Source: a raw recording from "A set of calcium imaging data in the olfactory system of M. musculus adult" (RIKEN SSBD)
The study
The authors use two-photon GCaMP imaging in living adult mice to record sensory neuron cell bodies, their axon terminals in glomeruli, and mitral/tufted (M/T) cell dendrites and cell bodies, comparing activity during nasal airflow and during odors.

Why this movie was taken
It is one of repeated trials in the same field (posterior2) at airflow rates 50, 100, 200 and 300, evidently to compare rates and trials; this is rate 200 (probably mL/min), trial 3. It shows M/T cell dendrites in olfactory bulb glomeruli; GCaMP variant and mouse line are not recorded. Both panels show the same 509 x 509 µm field (1.99 µm per pixel). Left: fluorescence in gray, fixed contrast. Right: dF/F against the 0-9 s mean, blurred by 4 µm; black no change, red +30%, yellow +80%, white +150% or more, blue -25%, cyan -50%. 104 frames, 0.429 s apart, 0.0-44.2 s, 3-frame running mean. Stimulus times are not recorded; onset near 13 s is only inferred from sampled trials of the series, and the end is unknown. No motion or bleaching correction; sniffs cannot be resolved, and flicker or banding may be aliasing.

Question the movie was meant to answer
Does M/T dendrite calcium signal change during nasal airflow at this rate, and if so where, when and in which direction?

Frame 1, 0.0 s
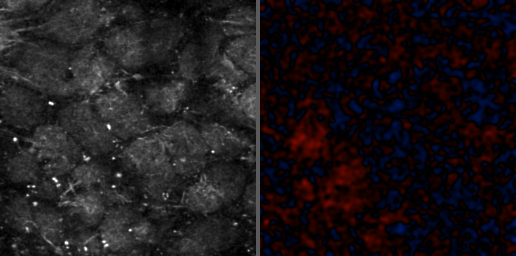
Mitral and tufted cells, the olfactory bulb's output neurons, send apical dendrites into glomeruli, where they branch into tufts; here GCaMP fills the tufts, so each glomerulus appears as a rounded patch of fine neuropil, roughly 60-100 µm wide, set off by darker borders that probably hold unlabelled periglomerular cells and glia. Bright fibres crossing some borders are probably dendritic shafts. From other work, each glomerulus collects axons from sensory neurons expressing one odorant receptor. Their glutamate depolarizes the tufts and raises calcium, while periglomerular and short-axon cells inhibit both the terminals and the tufts. Many sensory neurons also respond to the pressure of moving air, so airflow without odor can drive this circuit; the trial asks which glomeruli it excites and which it suppresses.

At present the tufts are near rest. Calcium across most of the field deviates only in small, mixed-sign speckles, mostly noise, but a few neighbouring glomeruli sit modestly above their own 0-9 s mean, as coherent, glomerulus-sized patches. Since that mean includes this moment, they are slightly more active now than later in baseline, probably from spontaneous or breathing-driven input, or a response still decaying. Slow bleaching would be expected to raise the whole field more evenly.

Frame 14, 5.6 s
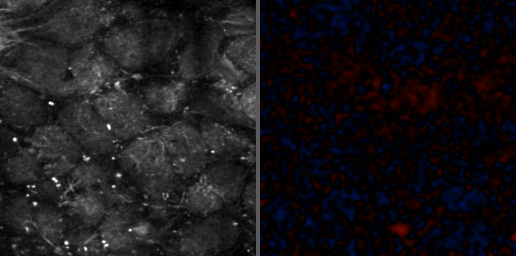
The tufts remain in spontaneous, pre-stimulus activity, with no sustained change across the field. The raised glomeruli at the start returned to about their baseline mean within 0.9 s, which fits a brief input or a response already decaying and argues further against bleaching. Since then, faint patches above and below the mean have come and gone in different glomeruli; the fibre-rich glomerulus at the lower right, for example, rose by about 5% at 0.9-1.3 s. Probably breathing-driven input is being sampled at different phases as the scan crosses the field, so the weak strip across several glomeruli at 5.6 s need not be a shared response.

One site behaves differently: a small, compact tuft, about 30 µm across, near the lower edge lay about 7-12% below its mean until 1.7 s, crossed it near 2.6 s and has stayed about 6-11% above it from 3.0 to 5.6 s. A rise lasting nearly 3 s while its neighbours stay near baseline suggests a local burst of spontaneous input or a release from periglomerular inhibition. The tissue does not move measurably, so drift is an unlikely cause.

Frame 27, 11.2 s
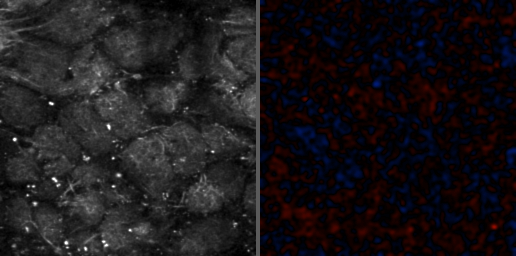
The tufts are still in spontaneous activity, with no airflow response yet, but individual glomeruli now fluctuate more distinctly. The compact tuft near the lower edge lost its raised calcium by 6.4 s, fell below its mean by 7.3 s and stayed low through 9.4 s before recovering by 11.2 s. The nearby glomerulus with conspicuous dendritic fibres went from low at 5.6 s to slightly high at 6.4-7.3 s, then low again at 8.6-9.4 s. Another glomerulus in the left half dipped at 9.4-10.3 s, while one below it was raised at 9.4 s.

Opposite signs confined to separate glomeruli argue against bleaching or a uniform brightness change and suggest that each tuft follows its own sensory drive and periglomerular inhibition. Repeated swings weaken my earlier reading of the compact tuft as a single burst: slow alternation could be faster breathing-locked calcium aliased by the frame rate. Later airflow responses must therefore outlast or exceed these swings.

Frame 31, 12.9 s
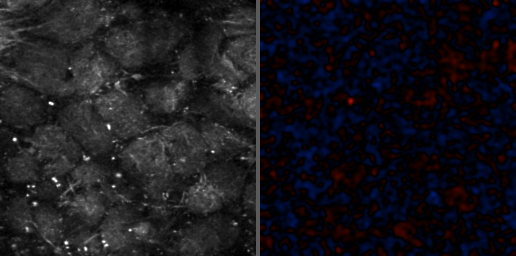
The tufts are still fluctuating around rest as the inferred onset approaches, with no change clearly beyond earlier baseline swings. One glomerulus in the left half was about 4-5% below its mean from 11.2 to 12.0 s, then drifted back. In the lower-left glomerulus near the crossing fibres, calcium rose about 5% by 11.6 s, stayed up through 12.4 s and returned near baseline by 12.9 s. The glomerulus just above those fibres rose by only 2-3% at 12.4 s and is fading last, while the small tuft on their other side stays slightly low. Adjacent glomeruli may therefore receive separate receptor inputs at different breathing phases, but changes this small are close to noise, and aliasing could create the apparent lag.

The compact tuft rose again by 12.0 s and is now declining, consistent with repeated swings. The fibre-rich glomerulus switched from low at 11.6-12.4 s to slightly high at 12.9 s. A dim upper-right glomerulus has stayed mildly raised since 12.0 s. Early airflow drive is possible there, but only persistence or growth would distinguish it from baseline.

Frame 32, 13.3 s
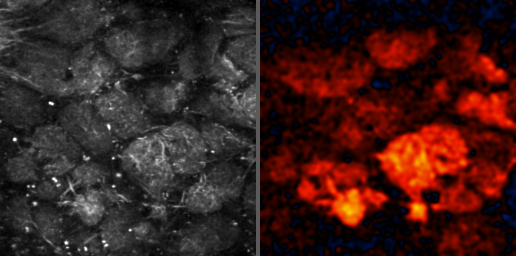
The mitral/tufted tufts have switched abruptly from spontaneous activity to a strong calcium response, almost certainly to airflow starting. Within one frame the large central pair of glomeruli, the lower-left glomerulus and a small tuft beneath the pair rose about 30-60% above baseline, far beyond any earlier swing. Glomeruli at the right edge and top centre rose about 15-30%, and the mid-field and upper-left ones only about 10%. Because each frame is a three-frame mean, the underlying jump is probably larger and its exact start uncertain by a frame.

The step grows from the upper to the lower part of the field, so if the scan runs in that direction, the upper tufts may have been imaged before flow began; this first map cannot yet rank their sensitivity. Tufts lying along the lower edge stay flat, though, beside strongly rising ones, so some selectivity is real. Sensory neurons carrying different receptors probably differ in sensitivity to moving air and give their glomeruli unequal glutamate drive. Calcium also rises along the crossing fibres beside the lower-left glomerulus, consistent with spikes spreading through apical dendrites. The rise follows glomerular outlines, and the tissue shows no measurable movement.

The compact tuft near the lower edge has not joined, and no glomerulus is clearly suppressed. The mildly raised upper-right glomerulus grew little.

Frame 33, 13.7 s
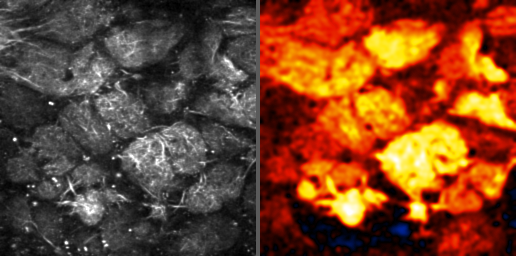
Airflow drive now recruits tufts across most of the field. The central pair reaches about +80-110% and the lower-left glomerulus with its crossing fibres about +130%, which running-mean smoothing of one abrupt jump could produce. The top-centre glomerulus climbs from about +15% to +80%, the upper-left ones from about +10% to +55-60%, and the two mid-field glomeruli from about +10% to +55-65%. These steps are as large as the central pair's, and the uppermost glomerulus starts only now. A start that is later toward the top of the field is better explained by scan order, with upper rows imaged before the flow began, than by slower sensory input.

Selectivity remains: one left-side glomerulus stays within about 10% of baseline beside strongly active neighbours, probably because its receptor input is insensitive to flow or inhibition cancels it. The compact tuft near the lower edge drops about 10% below its mean. Lateral inhibition through periglomerular or short-axon cells, or loss of its own sensory input, could do this, but the dip is still within the compact tuft's baseline swings.

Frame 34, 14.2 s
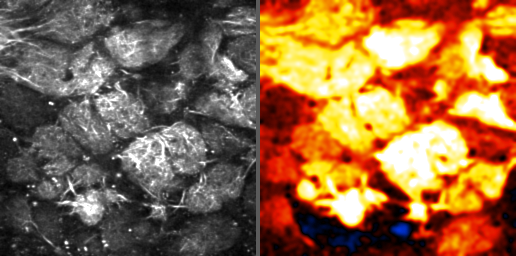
Mitral/tufted tufts are still gaining calcium as airflow input takes hold. The central pair, the lower-left glomerulus, the top-centre glomerulus and two groups toward the right edge now reach about +125-150% or more, while the mid-field pair and upper-left glomeruli pass roughly +105-120%. The central pair's near-even steps over three frames are what running-mean smoothing makes of one abrupt jump, so the underlying rise may already be complete; only continued growth would show a slower build-up.

Differences in strength persist. Several right-side and lower glomeruli rise only moderately, and the insensitive left-side glomerulus gains little, possibly from scattered light out of its neighbours.

The compact tuft near the lower edge is now about 20% below its mean, deeper than any of its baseline dips, and the lower-left corner tuft, beneath the lower-left glomerulus, also begins to sink. A fall while neighbours rise, before any tissue movement, favours airflow-evoked suppression. It could come from periglomerular or short-axon inhibition or from reduced glutamate input; in odor experiments, suppressed tufts usually showed less glutamate arriving too [PMC8059884]. It must still outlast the tuft's 2-3 s baseline dips to be convincing.

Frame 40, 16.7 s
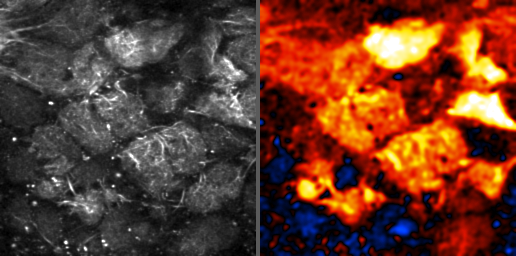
The mitral/tufted response peaks at about 14.6 s, then separates into sustained, decaying and reversing glomeruli. The top-centre glomerulus and the triangular one at the right edge still hold about +130-140%, whereas the central and mid-field pairs fall to roughly +45-60% and the upper-left glomeruli to about +35-45%. The small tuft beneath the central pair collapses fastest, from about +145% to +10-15%. Such unequal decay argues against one shared indicator decay rate. Sensory adaptation and feedback inhibition of axon terminals probably differ between glomeruli, though the airflow could already have ended.

The glomerulus just above the crossing fibres reverses: about +65% at 14.2 s, near baseline by 15.9 s and below it from 16.3 s. One left-edge tuft follows a smaller version of this course, while the lower-left corner tuft never rises and sits about 10% low. Excitation followed by suppression suggests slower periglomerular or short-axon inhibition overtaking the initial drive, or sensory input falling below its resting level.

The compact tuft has now stayed about 25-30% low for over 2 s, strengthening the case for suppression. The tissue slides by about 1 µm during 15-17 s, so slight focus change or blood absorption may add to weaker dips, but the compact tuft had already fallen before that.

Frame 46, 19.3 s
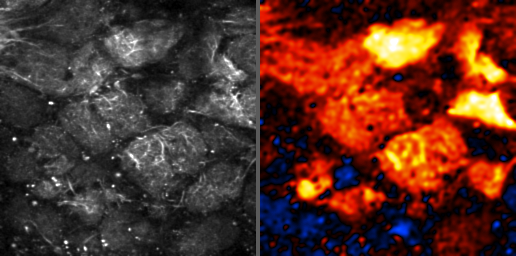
Airflow drive has settled into a slow, unequal decline, with some mitral/tufted tufts holding a plateau. The top-centre and triangular right-edge glomeruli lose only a little and still carry roughly +110-115%, and the upper-right group about +80-100%. Calcium this high some 6 s after onset is hard to explain as indicator decay, so input probably continues, making my suggestion that the flow had already ended less likely.

Elsewhere adaptation or feedback inhibition seems stronger: the mid-field pair slips to about +35-40% and the lower-left glomerulus by the crossing fibres to about +30%. The small tuft bordering it instead dips to about +70% at 18.0 s and climbs back to about +95%, and the left member of the central pair regains a little at the same time, before its right member fades. Input to some tufts therefore still fluctuates, perhaps with breathing or small changes in flow.

The compact tuft has stayed low for over 5 s, outlasting its baseline dips. The glomerulus just below the triangular one has given up its small early rise and sits at about baseline. The field now lies about 1.3 µm from where it began, so a small focus change cannot be dismissed for weak dips. The compact tuft's loss is too early and too large for that, which leaves lateral inhibition or reduced sensory input, and possibly blood absorption.

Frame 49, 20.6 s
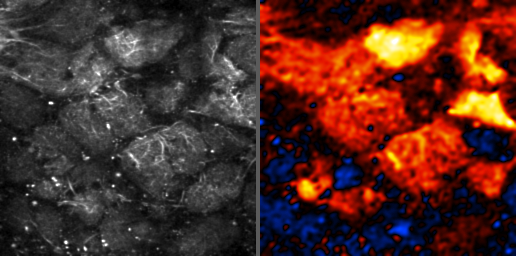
The excited mitral/tufted tufts lose calcium together but by different amounts. The left member of the central pair falls fastest, from roughly +60% to +40%, and its right member from about +40% to +30%, so the left member's lead is shrinking and the divergence I noted there was mostly a delay. The triangular glomerulus drops from about +115% to +90%, and the top-centre glomerulus from about +110% to +95% at 20.2 s before regaining a little. The small tuft by the lower-left glomerulus falls from about +95% to +70%. A dip shared by separate glomeruli points to slightly weaker common drive, from flow or breathing, on top of local adaptation; the large remaining signals mean airflow input probably continues.

One thick dendritic branch in the central pair still holds about +70% as the fine neuropil around it fades. Thick dendrites clear calcium more slowly for their volume, though that branch may belong to a more active cell or be less diluted by unresponsive neuropil.

Just below the triangular glomerulus, its weakly responding neighbour slips to roughly 5-10% below baseline, while the glomerulus above the crossing fibres stays about 12% low. Growing inhibition or weaker sensory input could explain so small a fall. The compact tuft remains low.

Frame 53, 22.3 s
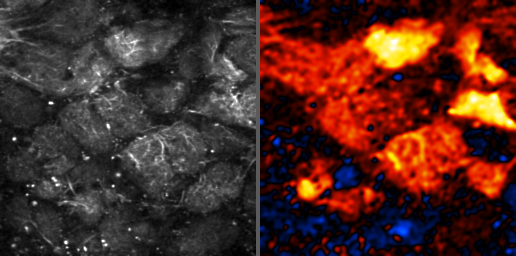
Most mitral/tufted tufts partly recover, so the preceding drop was a shared dip in drive rather than the start of steady decay. The top-centre glomerulus returns to about +105-110% near 21.9 s, the small tuft by the lower-left glomerulus to about +80%, and the central pair to about +40-45%, with its thick branch still highest; the triangular glomerulus gains only slightly, to about +95%. By 22.3 s the top-centre and upper-right glomeruli are slipping again. Separate glomeruli recovering together suggest a common change in breathing or flow, perhaps aliased by the frame rate.

The right member of the mid-field pair does not share this recovery: it falls from about +30-35% to +15-20%, while its left member stays near +30-35%. A gap that opens between adjoining glomeruli points to separate sensory drive or local periglomerular inhibition. The still-large signals elsewhere mean input probably continues.

The glomerulus below the triangular one recovers to within a few percent of baseline, and the tissue at the lower-left corner also moves back toward it. This weakens the idea of slowly building inhibition there. The compact tuft and the glomerulus above the crossing fibres stay low, making theirs the more persistent suppression.

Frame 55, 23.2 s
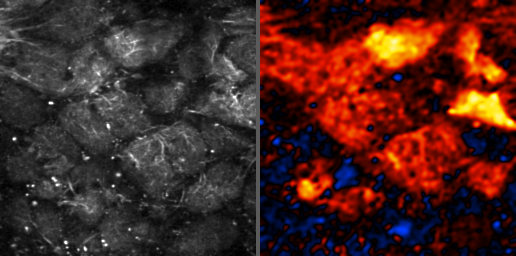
The mitral/tufted tufts now lose calcium broadly, so the partial recovery was brief. In under a second the central pair falls from about +35-45% to +20-25%, and its thick branch drops with it from about +70% to +55% while staying the highest point there. The top-centre glomerulus falls from about +95% to +75%, and the triangular one from about +95% to +80%. Both remain strongly raised, so some airflow input may continue, but a loss shared by so many tufts is steeper than the slow decline before it and fits weakening common drive better than separate local adaptation.

The right member of the mid-field pair dips to about +13% and is back near +18%, while its left partner slips below +30%. The gap between them narrows mainly because the left member falls, so the right member's recovery is too small to call an event.

Left-edge tufts slip slightly further below baseline, still within the size of earlier swings. The glomerulus above the crossing fibres stays suppressed, and the compact tuft, still about 25% low, begins to lift slightly.

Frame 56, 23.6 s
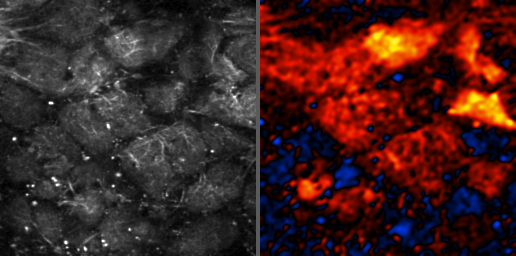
Airflow-driven calcium keeps falling together in nearly all excited mitral/tufted tufts, faster than in the earlier slow decline. In one frame the triangular glomerulus drops from about +80% to +60%, the top-centre one from about +75% to +60%, the small tuft bordering the lower-left glomerulus from about +65% to +50%, and the mid-field pair by about a fifth. The central pair falls proportionally most, from about +20-25% to +10-15%, and its thick branch to roughly +40%. A shared step could mean weakening airflow or a breathing phase with less input; the signals that remain mean it is too early to call the flow's end.

The clearest reversal is in the fibre-rich glomerulus at the lower right, which goes from near baseline to about -10%, while the tissue just above it stays raised but fades. A visible border between them and opposite signs show two adjoining glomeruli, probably with separate input and inhibition. Since this tissue swung before airflow, one dip is not yet sustained suppression. The compact tuft is still low but lifting, to about -20%.

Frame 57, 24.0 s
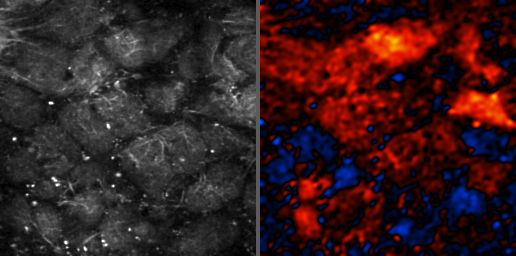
The mitral/tufted tufts are probably losing their airflow drive, since the shared fall continues in every glomerulus that had resisted it. The triangular glomerulus drops to about +40%, the top-centre one to roughly +30-55%, and the small tuft by the lower-left glomerulus to about +25%. The mid-field pair falls to about +10-15%, and the central thick branch to about +20%. A loss shared by so many glomeruli favours flow ending near 23-24 s, about 10 s after onset, with calcium clearing and indicator decaying, over separate local adaptation. A low-input breathing phase remains possible until the fall proves lasting.

One tuft does the opposite: just below that small tuft, near the lower-left corner, calcium rises to about +20%. This tuft had been about 10% below baseline for most of the flow and returned to baseline only one frame earlier, so its rise as the drive fails fits release from periglomerular or short-axon inhibition, or a true OFF input, though a spontaneous burst is possible.

The fibre-rich glomerulus sinks further below baseline, and the left-side glomerulus that responded early and then faded is slightly low. In the compact tuft suppression is lifting as the excitation fades, while the glomerulus above the crossing fibres stays low.

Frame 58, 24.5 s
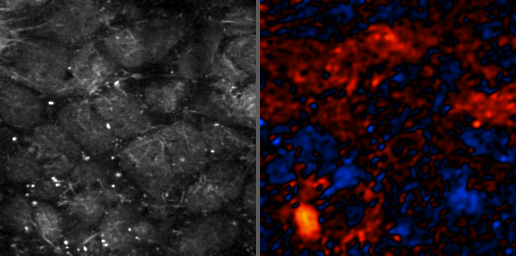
Airflow drive to the mitral/tufted tufts has very probably stopped, because calcium keeps collapsing even in the glomeruli that held it longest. The top-centre glomerulus falls to about +10-25%, the triangular one to roughly +10-20%, and the mid-field and central pairs nearly reach baseline, the thick branch no longer standing out. Several large, near-even steps are what running-mean smoothing makes of an abrupt end plus indicator decay, so a brief low-input breathing phase looks less likely.

The tuft near the lower-left corner climbs further, from about +20% to +50%, filling its whole outline and visibly brightening in the raw fluorescence. Its rise as neighbours fall strengthens the OFF-response reading, probably rebound or release from periglomerular or short-axon inhibition, though one occurrence cannot exclude spontaneous input.

The compact tuft keeps recovering, to about -12%, in step with the loss of excitation elsewhere. The glomerulus above the crossing fibres stays about 13% low. The fibre-rich glomerulus, near baseline for most of the flow, has only now gone to about -14%, and several left-side tufts dip with it. Ending the flow therefore lifts suppression in one tuft while lowering calcium below rest in others, probably because inhibition outlasts excitation there or resting input is briefly reduced.

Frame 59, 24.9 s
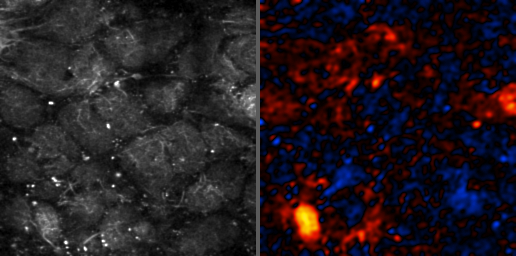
The mitral/tufted tufts have nearly finished losing their airflow response, while OFF-type calcium signals appear in a few places. The main body of the triangular glomerulus drops to about +10% and the top-centre one to roughly +5-15%. The central and mid-field pairs sit near baseline, supporting the end of airflow.

At the right edge, the tissue adjoining the triangular glomerulus reverses, rising from about +15-20% to +35-45% and brightening in the raw fluorescence. It had stayed near baseline while the triangular body was strongly excited, which with its sharp boundary shows a separate glomerulus. The lower-left corner tuft reaches about +50-75%; its three steps could be one abrupt jump smoothed by the running mean. Two separated rises as drive ends strengthen the OFF reading, probably rebound or release from periglomerular or short-axon inhibition.

The compact tuft is now only about 6% low, and the left-side tufts that dipped as flow ended begin to recover. Low calcium persists above the crossing fibres and in the fibre-rich glomerulus, so the tufts return to rest unevenly.

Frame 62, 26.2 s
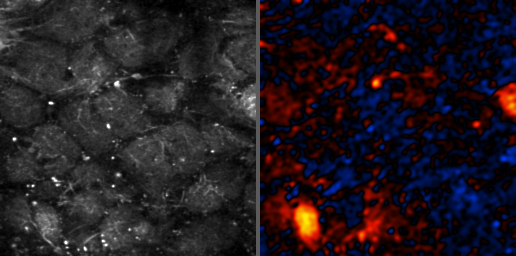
With airflow drive gone, most mitral/tufted tufts settle at or slightly below baseline, while the OFF-responding tufts hold their calcium. The lower-left corner tuft peaks near +75% and still carries about +65-70%, and the right-edge tuft strengthens to roughly +50%. Other glomeruli lost most of their signal in about 1.5 s, so these plateaus probably need continuing input or firing, favouring sustained rebound or disinhibition over one brief burst. A third rise builds gradually in the lower-edge glomerulus beside the compact tuft, from about +10% to +20%. The compact tuft itself is now near baseline, so suppression there has largely lifted.

The right member of the mid-field pair drifts to about -5%. This mild undershoot could be inhibition outlasting excitation, though the small shift of the tissue since baseline could contribute. Low calcium in the fibre-rich glomerulus and above the crossing fibres weakens but persists. The top-centre glomerulus keeps only a small arc of raised calcium.

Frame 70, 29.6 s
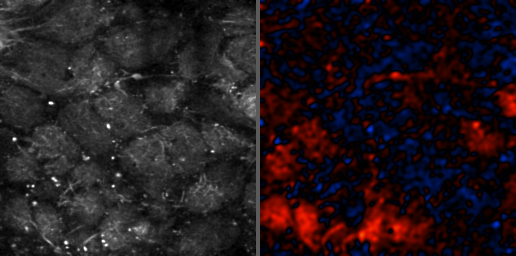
After airflow, the mitral/tufted tufts show staggered OFF-type activity: the first responders decline while others rise. The lower-left corner tuft falls steadily from about +65% to +25-30% and the right-edge tuft from about +50% to +20-25%. Both take over 3 s, slower than the collapse when airflow ended, so drive probably winds down gradually rather than stopping abruptly.

Meanwhile the lower-edge glomerulus beside the compact tuft keeps rising to about +30% near 28.5 s before easing. Two adjoining left-side glomeruli rise by 27.5 s to about +10-15% and hold, the left-edge tuft beside the corner tuft reaches about +20%, and a glomerulus flanking the central pair toward the right edge climbs to around +10%. The compact tuft, suppressed during airflow, moves from near baseline to about +24%, suggesting rebound or release from periglomerular inhibition. That is about twice its largest pre-airflow swing, though resumed breathing-linked activity remains possible.

The central pair stays near baseline, and the low calcium in the fibre-rich glomerulus continues to lift. Selective rises argue against bleaching, though slight focal drift may contribute to the weaker ones.

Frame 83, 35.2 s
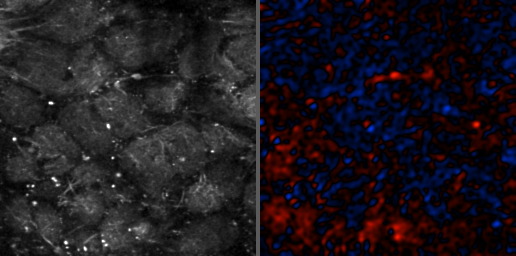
The mitral/tufted tufts are winding down their post-airflow activity and returning toward rest, each on its own schedule. The right-edge tuft falls close to baseline by 34.3 s, and the glomerulus flanking the central pair by 32.6 s. The corner tuft drops to roughly +10%, while its left-edge neighbour, which peaked later and much lower, ends at a similar level. Rebound or disinhibited firing therefore probably ends independently in each glomerulus.

One left-side glomerulus dips to about +5% at 30.5 s, climbs back to about +10% by 31.3 s, then fades after 33.5 s, so my description of it as holding was too simple. The compact tuft sinks from about +25% to near baseline by 33 s and is back near +15% at 35.2 s, favouring resumed spontaneous, perhaps breathing-linked swings over a lasting rebound.

The low calcium in the fibre-rich glomerulus has lifted, and the mid-field pair lies only a few percent below baseline. A thin process above that pair remains raised; persistent calcium is possible, but bright specks nearby show paired edges and the field still lies about 1 µm from its starting position, so displacement is likely.

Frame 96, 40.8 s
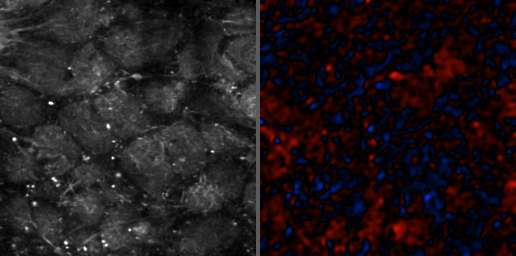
The mitral/tufted tufts are back in asynchronous, spontaneous-like activity, with separate glomeruli rising and falling on their own schedules. One of the two adjoining left-side glomeruli builds from about +4% at 35.2 s to +15-20% by 38.6-39.1 s, the signal concentrating in its upper part, then falls to about +5% by 39.9 s. The quick fall suggests its drive stopped abruptly and the indicator cleared. Coming some 15 s after airflow ended, it is more probably spontaneous or breathing-linked input than an OFF response. Its left-edge neighbour stays near +8-9% throughout, so the two glomeruli have separate drive.

The compact tuft fades by 37.8 s and rises again to about +15% by 40.8 s, supporting resumed swings some 5 s apart. The dim upper-right glomerulus turns mildly positive by 36.0 s and fluctuates, as it did before airflow. The mid-field pair returns to about baseline, so its slight undershoot was not bleaching, although a deficit of only a few percent is too small to assign to inhibition. The thin process stays raised beside specks with paired edges, so displacement remains likely there.

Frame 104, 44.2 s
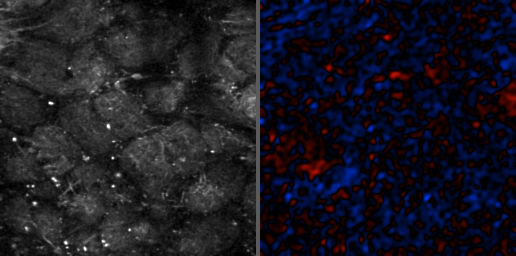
The mitral/tufted tufts end the trial in weak spontaneous-like activity, now with a shared sag that the earlier independent swings lacked. At 41.2 s the compact tuft, its lower-edge neighbours and the dim upper-right glomerulus with the one beside it are raised by about 5-15%; most fade by 42.9 s, and by 43.8 s much of the field lies a few percent below baseline. A dip this broad within about 2 s is too fast for bleaching, and the tissue does not shift sideways with it. Less breathing-driven input is possible, but so is a small change of focus depth.

Local drive persists against this sag. A right-edge tuft stays raised to about +10%, and a small tuft at the lower side of one left-side glomerulus climbs to a similar level by 44.2 s, while the glomerulus above the crossing fibres falls to about -11%. Separate input or lateral inhibition could explain these opposite signs.

None approaches the airflow response. In this trial, flow probably excited most glomeruli strongly, suppressed a few and left delayed OFF activity in others.

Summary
Mitral and tufted cells receive sensory-neuron glutamate in glomeruli, while periglomerular and short-axon cells inhibit both axon terminals and tufts; the sensory neurons also sense air pressure [PMC8007577]. Before about 13 s, individual glomeruli fluctuated by 5-10%, independently, probably from spontaneous or breathing-linked input. From 13.3 s, calcium rose abruptly across most glomeruli, peaking near 14.6 s at +150% or more in places. Responses then diverged. The top-centre and triangular right-edge glomeruli held about +90-110% until about 22 s, with small shared dips, while the central and mid-field pairs decayed. The glomerulus above the crossing fibres went from excitation to suppression by 16.3 s, a compact lower-edge tuft stayed 25-30% low, and a lower-left corner tuft about 10% low. From about 23 to 24.9 s the excitation collapsed together, probably because airflow ended. The corner tuft and a right-edge tuft then rose, to about +75% and +50%, and faded over several seconds, while the fibre-rich glomerulus dipped to about -14%. The compact tuft recovered as excitation fell and then overshot; by 35-44 s activity was weak and asynchronous again.

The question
Largely answered for this field. Calcium clearly changes, mostly upward: 13.3-14.6 s shows a rise across most of the field, 22.3 s shows which glomeruli sustain it, and 24.9 s shows its near-complete loss. The size, glomerular outlines and abrupt start and end argue against movement or bleaching. The compact tuft's decrease is firm: it came before the roughly 1 µm shift of the tissue that began near 15 s. The weaker, later decrease above the crossing fibres coincided with that shift, so focus may contribute. The three other trials at this rate repeat the onset at 13.3 s, the collapse at 23-25 s, both decreases and both late rises, so the pattern is reproducible. In one trial at rate 50, most excitation was gone by about 18 s, yet the compact tuft still recovered and the right-edge tuft still rose near 24-25 s, which supports flow lasting about 10 s and suggests that rate affects duration. Stimulus times are still inferred, and slow sampling hides sniff-locked timing.

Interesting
1. Two tufts rose as others collapsed (24.0-26.2 s), in every trial at this rate. The corner tuft was suppressed during flow, and in the rate-50 trial it began rising once excitation faded, so release from inhibition is likely; the right-edge tuft follows flow offset itself. OFF responses locked to stimulus end are known in neighbouring juxtaglomerular neurons [PMC3578271]. The rises are certain, the mechanism is not. Test: vary logged flow duration and image sensory terminals, then block GABA receptors locally.

2. Neighbouring glomeruli kept very different time courses during apparently constant flow, repeatably. Receptor-specific adaptation or presynaptic inhibition could explain this. I am confident of the difference, less so of its cause; trace odor in the air is also possible. Test: image terminals and tufts together, use cleaned air, and block GABA-B receptors.

3. One glomerulus reversed from about +65% at 14.2 s to below baseline by 16.3 s, and did so in the sibling trials. Slower inhibition could overtake excitation, but in odor experiments suppressed tufts usually also received less glutamate [PMC8059884], so falling input is as likely. Test: image a glutamate sensor with calcium in the same tufts, add a calcium-independent reference dye, and silence periglomerular or short-axon cells.

